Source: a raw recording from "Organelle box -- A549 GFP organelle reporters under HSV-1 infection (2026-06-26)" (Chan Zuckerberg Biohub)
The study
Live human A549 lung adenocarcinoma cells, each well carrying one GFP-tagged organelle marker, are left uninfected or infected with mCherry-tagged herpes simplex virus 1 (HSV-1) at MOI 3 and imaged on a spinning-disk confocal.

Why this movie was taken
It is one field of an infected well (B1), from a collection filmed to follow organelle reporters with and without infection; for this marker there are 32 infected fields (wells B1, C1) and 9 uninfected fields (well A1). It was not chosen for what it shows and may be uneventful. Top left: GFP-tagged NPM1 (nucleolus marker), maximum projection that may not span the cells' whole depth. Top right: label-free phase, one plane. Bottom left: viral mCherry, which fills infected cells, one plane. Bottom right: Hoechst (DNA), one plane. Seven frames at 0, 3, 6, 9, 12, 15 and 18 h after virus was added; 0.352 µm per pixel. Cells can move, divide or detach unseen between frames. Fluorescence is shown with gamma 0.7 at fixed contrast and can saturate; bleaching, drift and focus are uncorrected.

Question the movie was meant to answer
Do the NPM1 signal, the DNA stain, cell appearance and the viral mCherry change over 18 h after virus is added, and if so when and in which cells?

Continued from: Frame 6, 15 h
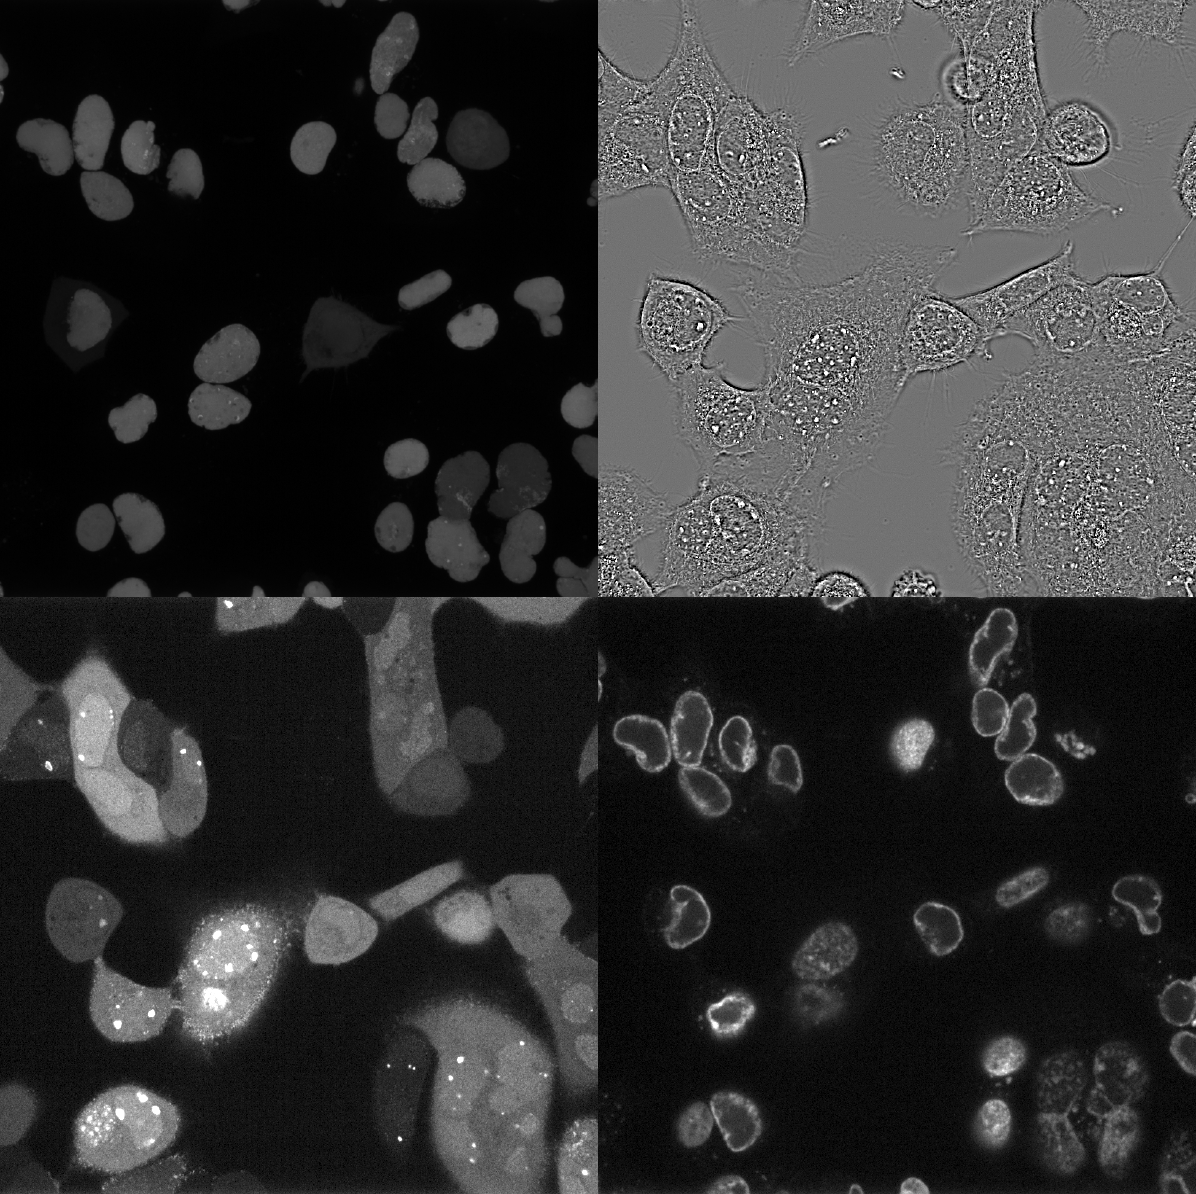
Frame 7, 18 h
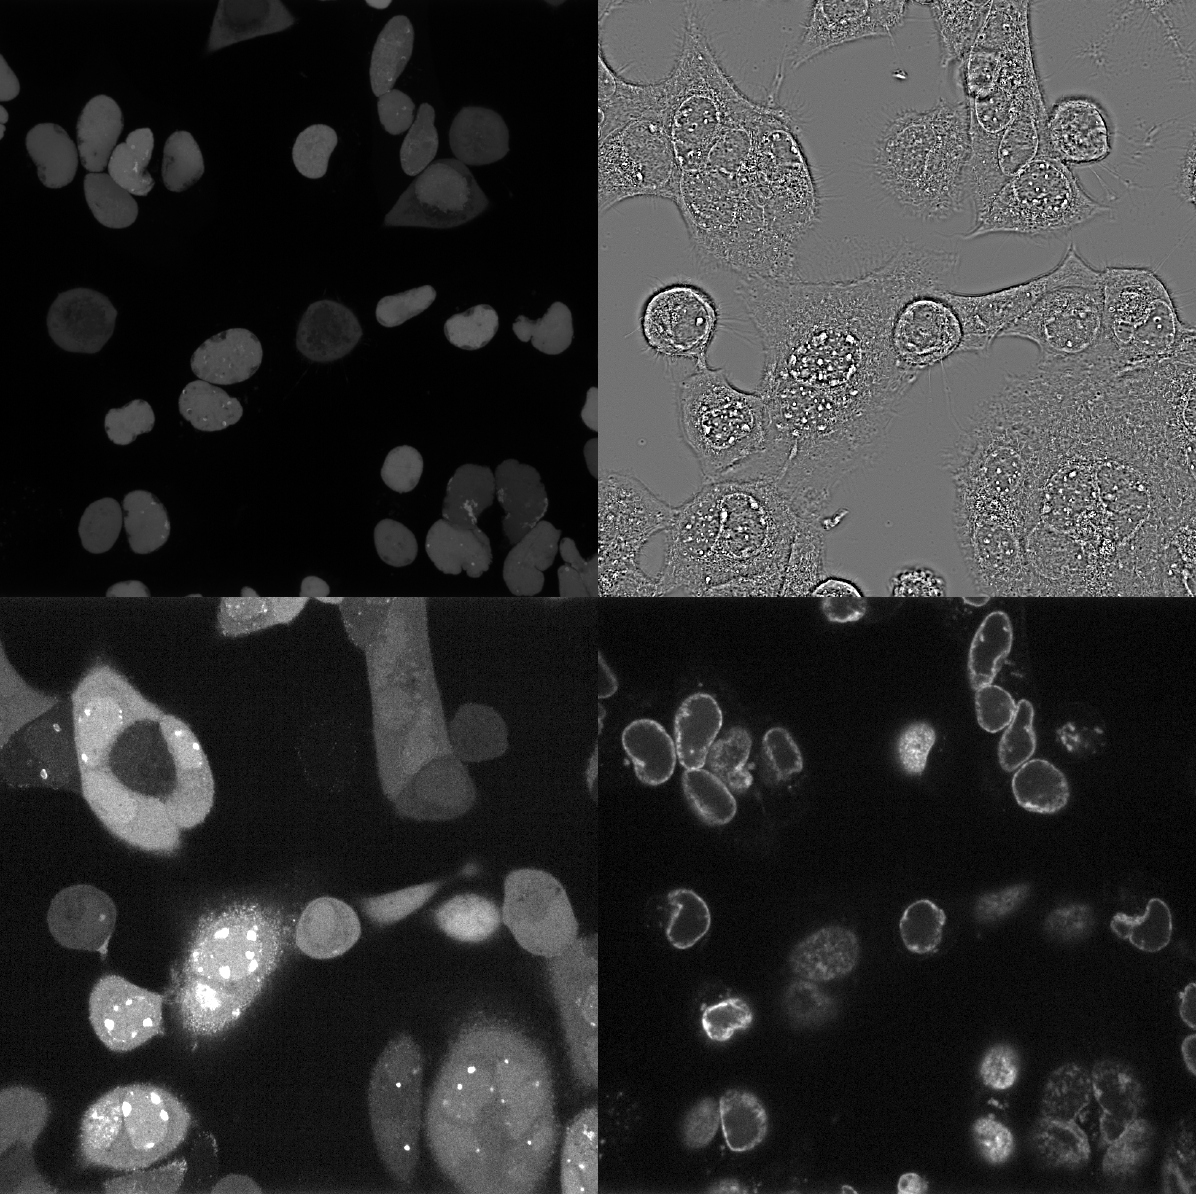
NPM1 escape from the nucleus is spreading through the late-infected cells. The left cell that was leaking at 15 h now has NPM1 throughout its rounded body, dimmer over the nucleus than around it, so the earlier leak was an intermediate stage. The compact cell has also gone from equal levels to cytoplasmic excess. The triangular cell below the upper-centre cluster and a cell at the top edge now show strong cytoplasmic NPM1 too. Hoechst rims persist in the left, compact and triangular cells, so NPM1 escapes while chromatin stays enclosed. Cytoplasmic excess and mCherry that stays brighter over the nucleus are not what simple mixing through a ruptured envelope predicts, so altered import or export, or exclusion by viral compartments, may contribute. Escape does not track mCherry level: the triangular cell is only weakly positive, whereas the brightest central cell retains nuclear NPM1.

Both earlier leakers have rounded, probably losing adhesion as they deteriorate. In the central cell and its left neighbour, nuclear mCherry puncta have grown, fitting continued viral protein accumulation, though aggregation remains possible.

The mCherry-poor upper-left cell retains only small NPM1 patches, about 2 µm² in all and little changed since 15 h, so nucleolar loss there is advanced but incomplete. The mCherry-negative cell above centre keeps diffuse NPM1 and Hoechst, but more mCherry specks now dot it, perhaps neighbours' virions on its surface.

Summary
Nucleoli assemble around active rDNA, and NPM1 scaffolds the granular component where ribosomal subunits mature. HSV-1 takes over the nucleus for its own transcription and genome replication. Most cells began with compact, bright NPM1 in evenly stained nuclei, though several lacked clear nucleoli. By 3 h many granular components were loosening before mCherry was detectable, in this and other infected fields but not consistently in uninfected ones. mCherry appeared in a few cells at 6 h and in many by 9 h, then mostly brightened to 18 h. NPM1 became nearly uniform in about three quarters of nuclei by 12 h. Hoechst outlined dim nuclear interiors in the multinucleate cell at 6 h and in many nuclei by 12 h, probably because viral replication compartments pushed chromatin outward. Between 15 and 18 h NPM1 entered the cytoplasm of several cells, two of which rounded, through a leaky envelope or altered transport. Early retraction was partly reversible, so it was not simply a step toward death.

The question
Largely answered: all four readouts change, and uninfected fields do not follow. mCherry rises asynchronously from 6 h. The typical bright-to-dim NPM1 ratio within nuclei falls from 3.6 at 0 h to 2.6 at 3 h, 1.4 at 9 h and 1.2 at 18 h; two other infected fields, one from each well, also end at 1.2–1.3, while two uninfected fields stay near 3.7–4.0. Rimmed Hoechst appears in some nuclei at 6 h and in about half by 9–18 h, against at most a few per cent in uninfected fields at 18 h. Cells retract by 6 h and some later respread or round again, whereas uninfected cells spread to fill their gaps. The number of nuclei in view stays near 37 here but rises from 28 to 52 and 33 to 47 in the uninfected fields, suggesting that infection stops population growth, although cells can also enter or leave. The best cell-by-cell evidence is late responders: the weakly mCherry-positive upper-left cell keeps its nucleolar mass until 12 h and mostly loses it by 15 h, and a binucleate cell loses its NPM1 masses as its mCherry first appears at 15 h. But the cell above centre has diffuse NPM1 with almost no mCherry, and some nuclei were diffuse at 0 h. Three-hour gaps prevent secure tracking, and one uninfected well cannot separate viral gene expression from other effects of the inoculum, so the cause of the 3 h loosening remains unproven.

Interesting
1. Infected cells may fuse. The faint cell below the multinucleate cell at 6 h has a distinct mCherry level, but by 9 h signal is nearly continuous and by 12 h similar around four nuclei. However, NPM1 still differs about twofold between the two nuclear pairs at 18 h, although NPM1 shuttles. In the upper-left ring the right-hand cell rises from near background at 12 h to almost its neighbours' level at 18 h, which its own viral expression could explain. Confidence in fusion is low to moderate, since overlap could mimic it. Mixed cells with two cytoplasmic dyes, membrane labelling and a glycoprotein B mutant would test it.

2. NPM1 escapes while the Hoechst rim persists (15–18 h), without tracking mCherry level. Uninfected fields also contain cells with cytoplasmic NPM1, some mitotic or apparently just divided, but those with interphase nuclei keep nucleoli; here they are gone. The escape is clear; its cause is not, and NPM1 ends lower over the nucleus than around it in three cells, more than simple mixing predicts. Lamin imaging with inert nuclear and import reporters would separate rupture from altered transport.

3. Nuclear mCherry bodies enlarge in the central cell and its left neighbour, where phase also shows conspicuous nuclear granules. They could be viral assembly sites or reporter aggregates. Growth is likely, though saturation exaggerates it, and identity is uncertain; capsid immunostaining and correlative electron microscopy would distinguish them.

